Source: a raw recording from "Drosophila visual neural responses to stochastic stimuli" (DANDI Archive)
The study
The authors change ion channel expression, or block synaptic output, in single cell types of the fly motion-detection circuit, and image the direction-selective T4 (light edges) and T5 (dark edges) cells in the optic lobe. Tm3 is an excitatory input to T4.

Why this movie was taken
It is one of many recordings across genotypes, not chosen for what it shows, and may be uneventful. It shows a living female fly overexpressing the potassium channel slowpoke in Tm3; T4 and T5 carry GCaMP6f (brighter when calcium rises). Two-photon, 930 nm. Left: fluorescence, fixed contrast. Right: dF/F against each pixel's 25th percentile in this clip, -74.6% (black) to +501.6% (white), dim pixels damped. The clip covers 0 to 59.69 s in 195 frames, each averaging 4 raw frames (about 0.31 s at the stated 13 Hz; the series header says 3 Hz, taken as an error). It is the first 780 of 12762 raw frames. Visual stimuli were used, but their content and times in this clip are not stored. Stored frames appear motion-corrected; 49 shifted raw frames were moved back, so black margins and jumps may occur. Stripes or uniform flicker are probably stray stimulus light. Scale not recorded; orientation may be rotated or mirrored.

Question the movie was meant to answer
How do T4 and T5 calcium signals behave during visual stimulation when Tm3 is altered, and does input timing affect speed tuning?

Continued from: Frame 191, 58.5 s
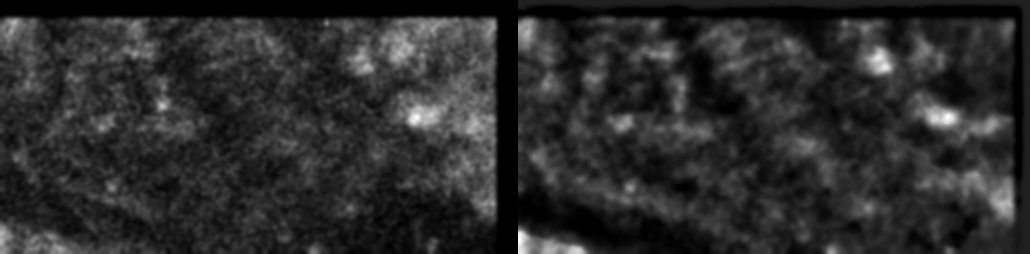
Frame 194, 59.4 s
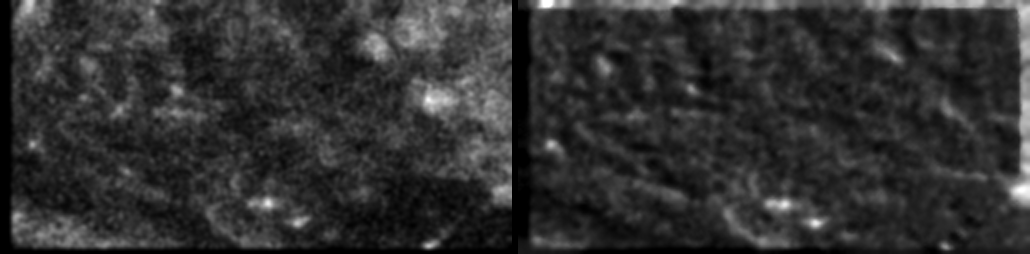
A small group of T4 or T5 processes probably begins a new calcium response once the brain image settles. By 58.8 s the tissue has shifted back and dF/F has collapsed, confirming that the broad signal at 58.5 s was displacement. At 59.1 s one bouton-like spot near the neuropil border, between the corner band and the bright patches, rises weakly. By 59.4 s it is strong in raw fluorescence too, joined by a second swelling and a curved process beside them, perhaps a neurite of a responding cell.

The bright patches barely move between these last two steps, so lateral drift cannot explain the rise. Sharper focus may add to it, since the patches become crisper and fine spots and fibres elsewhere also appear, some as thin edges typical of a slight offset.

The first bout opened at this same border at 11.1 to 11.4 s, 48 s earlier, also while the stray screen light was rising and after the same neurites near the corner band had responded. A repeat of the same light edge, driving mainly T4, is therefore the likeliest cause. The repeat says nothing about how Tm3 affects speed tuning.

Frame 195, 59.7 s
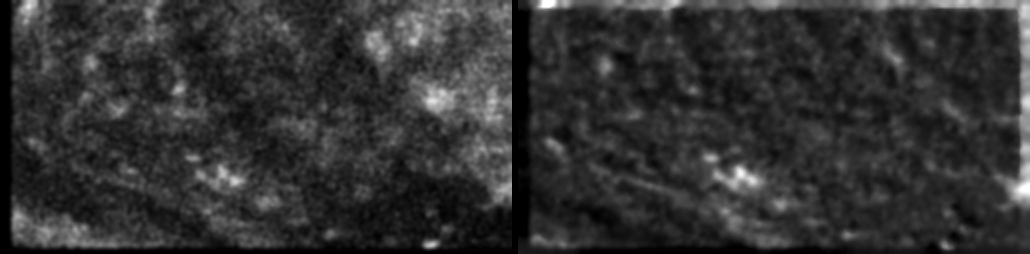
T4 or T5 calcium activity passes to a neighbouring group of processes within one 0.3 s step. The swellings active at 59.4 s drop close to baseline, leaving at most a dim spot near their old position. Farther into the neuropil, a tight cluster of about four bouton-like swellings rises strongly, in raw fluorescence too. The bright patches hardly move, so drift cannot carry the signal this far. The curved process also fades, while a straight fibre toward the band sharpens; it may be a neurite of newly responding cells.

The step runs away from the dark border, as in the first two bouts and opposite to the third and fourth. The pattern closely matches 11.7 s, which is again 48 s earlier, and the stray screen light is rising as it was then. A sequence that repeats so closely, after two passes in the other direction, is hard to explain by spontaneous activity. A light edge repeating its path across the retinotopic map is the likeliest cause, with T4 the likelier responder, though changed focus may exaggerate how abruptly the first group fades. The clip ends before recovery, and without the edge's real speed or a comparison across speeds, Tm3's effect on speed tuning stays untested.

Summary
T4 and T5 compare signals from neighbouring points in visual space, so the relative timing of inputs such as Tm3 should shape T4's preferred direction and speed. Here their processes respond in brief sweeps tied to slow changes in a field-wide glow, probably stray screen light. The glow rises from about 8.3 s, falls from 20.5 s, rises from 32.3 s, falls from 44.5 s and rises again from about 56 s. It adds almost equally to bright and dim tissue, and a control fly and another fly of this genotype show nearly the same schedule. Sweeps run at 11.1 to 13.8 s (rising light), 23.4 to 25.5 s (falling), 32.9 to 35.1 s (rising) and 45.2 to 46.8 s (falling), and one begins at 59.1 s (rising). The first two and the last run one way; the third and fourth run back. Neurites near the corner band respond before the first sweep (8.9 to 10.2 s), after the third (36.9 to 38.5 s) and before the last (56.6 to 57.2 s). Moving light and dark edges explain this best, with T4 probably answering brightening and T5 dimming. Between sweeps the cells rest, even while the light stays high. Broad dF/F jumps from 49 to 58.5 s are mainly displacement and focus change.

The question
The movie answers only partly. In a fly overexpressing slowpoke in Tm3, T4 and T5 still give brief, local and ordered responses that are very probably visual. The pattern at 56.9, 59.4 and 59.7 s repeats that at 8.9 to 9.2, 11.4 and 11.7 s, a 48 s cycle, and the sweep reverses between passes. A Tm3-driver control fly shows a similar sweep during the same first brightening (about 11.4 to 12.9 s), so the manipulation does not abolish the response. It does not answer whether input timing sets speed tuning. All four complete sweeps cross the tissue at nearly the same pace, about a fifth of the imaged width per second, so only one stimulus speed may have been sampled. The edges are inferred, T4 and T5 share one indicator, and GCaMP6f at 0.3 s per frame blurs fast kinetics. A normal-looking response could still hide a shifted tuning curve.

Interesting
1. The sweeps reverse direction between passes and the first pattern returns after 48 s. This argues strongly for a moving edge read out by the retinotopic map and against local spontaneous spread. I am confident of the sequence and fairly confident of the cause. The stimulus record would settle it, and edges at several speeds should change the travel speed in proportion.

2. Sweeps in the same direction recruit more similar sets of processes, whether the light rises or falls (map correlations 0.48 and 0.47), than sweeps in opposite directions (0.07 to 0.27). T4 and T5 subtypes with one preferred direction share a lobula plate layer, which could explain it; sharing part of a path or focal plane could too. Confidence is moderate. Separate T4 and T5 drivers would test it. The falling-light sweeps also cover less area, but labelling, focus and contrast could cause that as well as cell type.

3. The brightest patch rises by up to a third at 12.0 to 12.6 s, during the first sweep, without moving, and shows no comparable rise later. It may be a responsive terminal or cell body with high resting signal, though a focus change cannot be excluded. Confidence is low to moderate. A calcium-independent marker and volume imaging would separate labelling, focus and calcium.

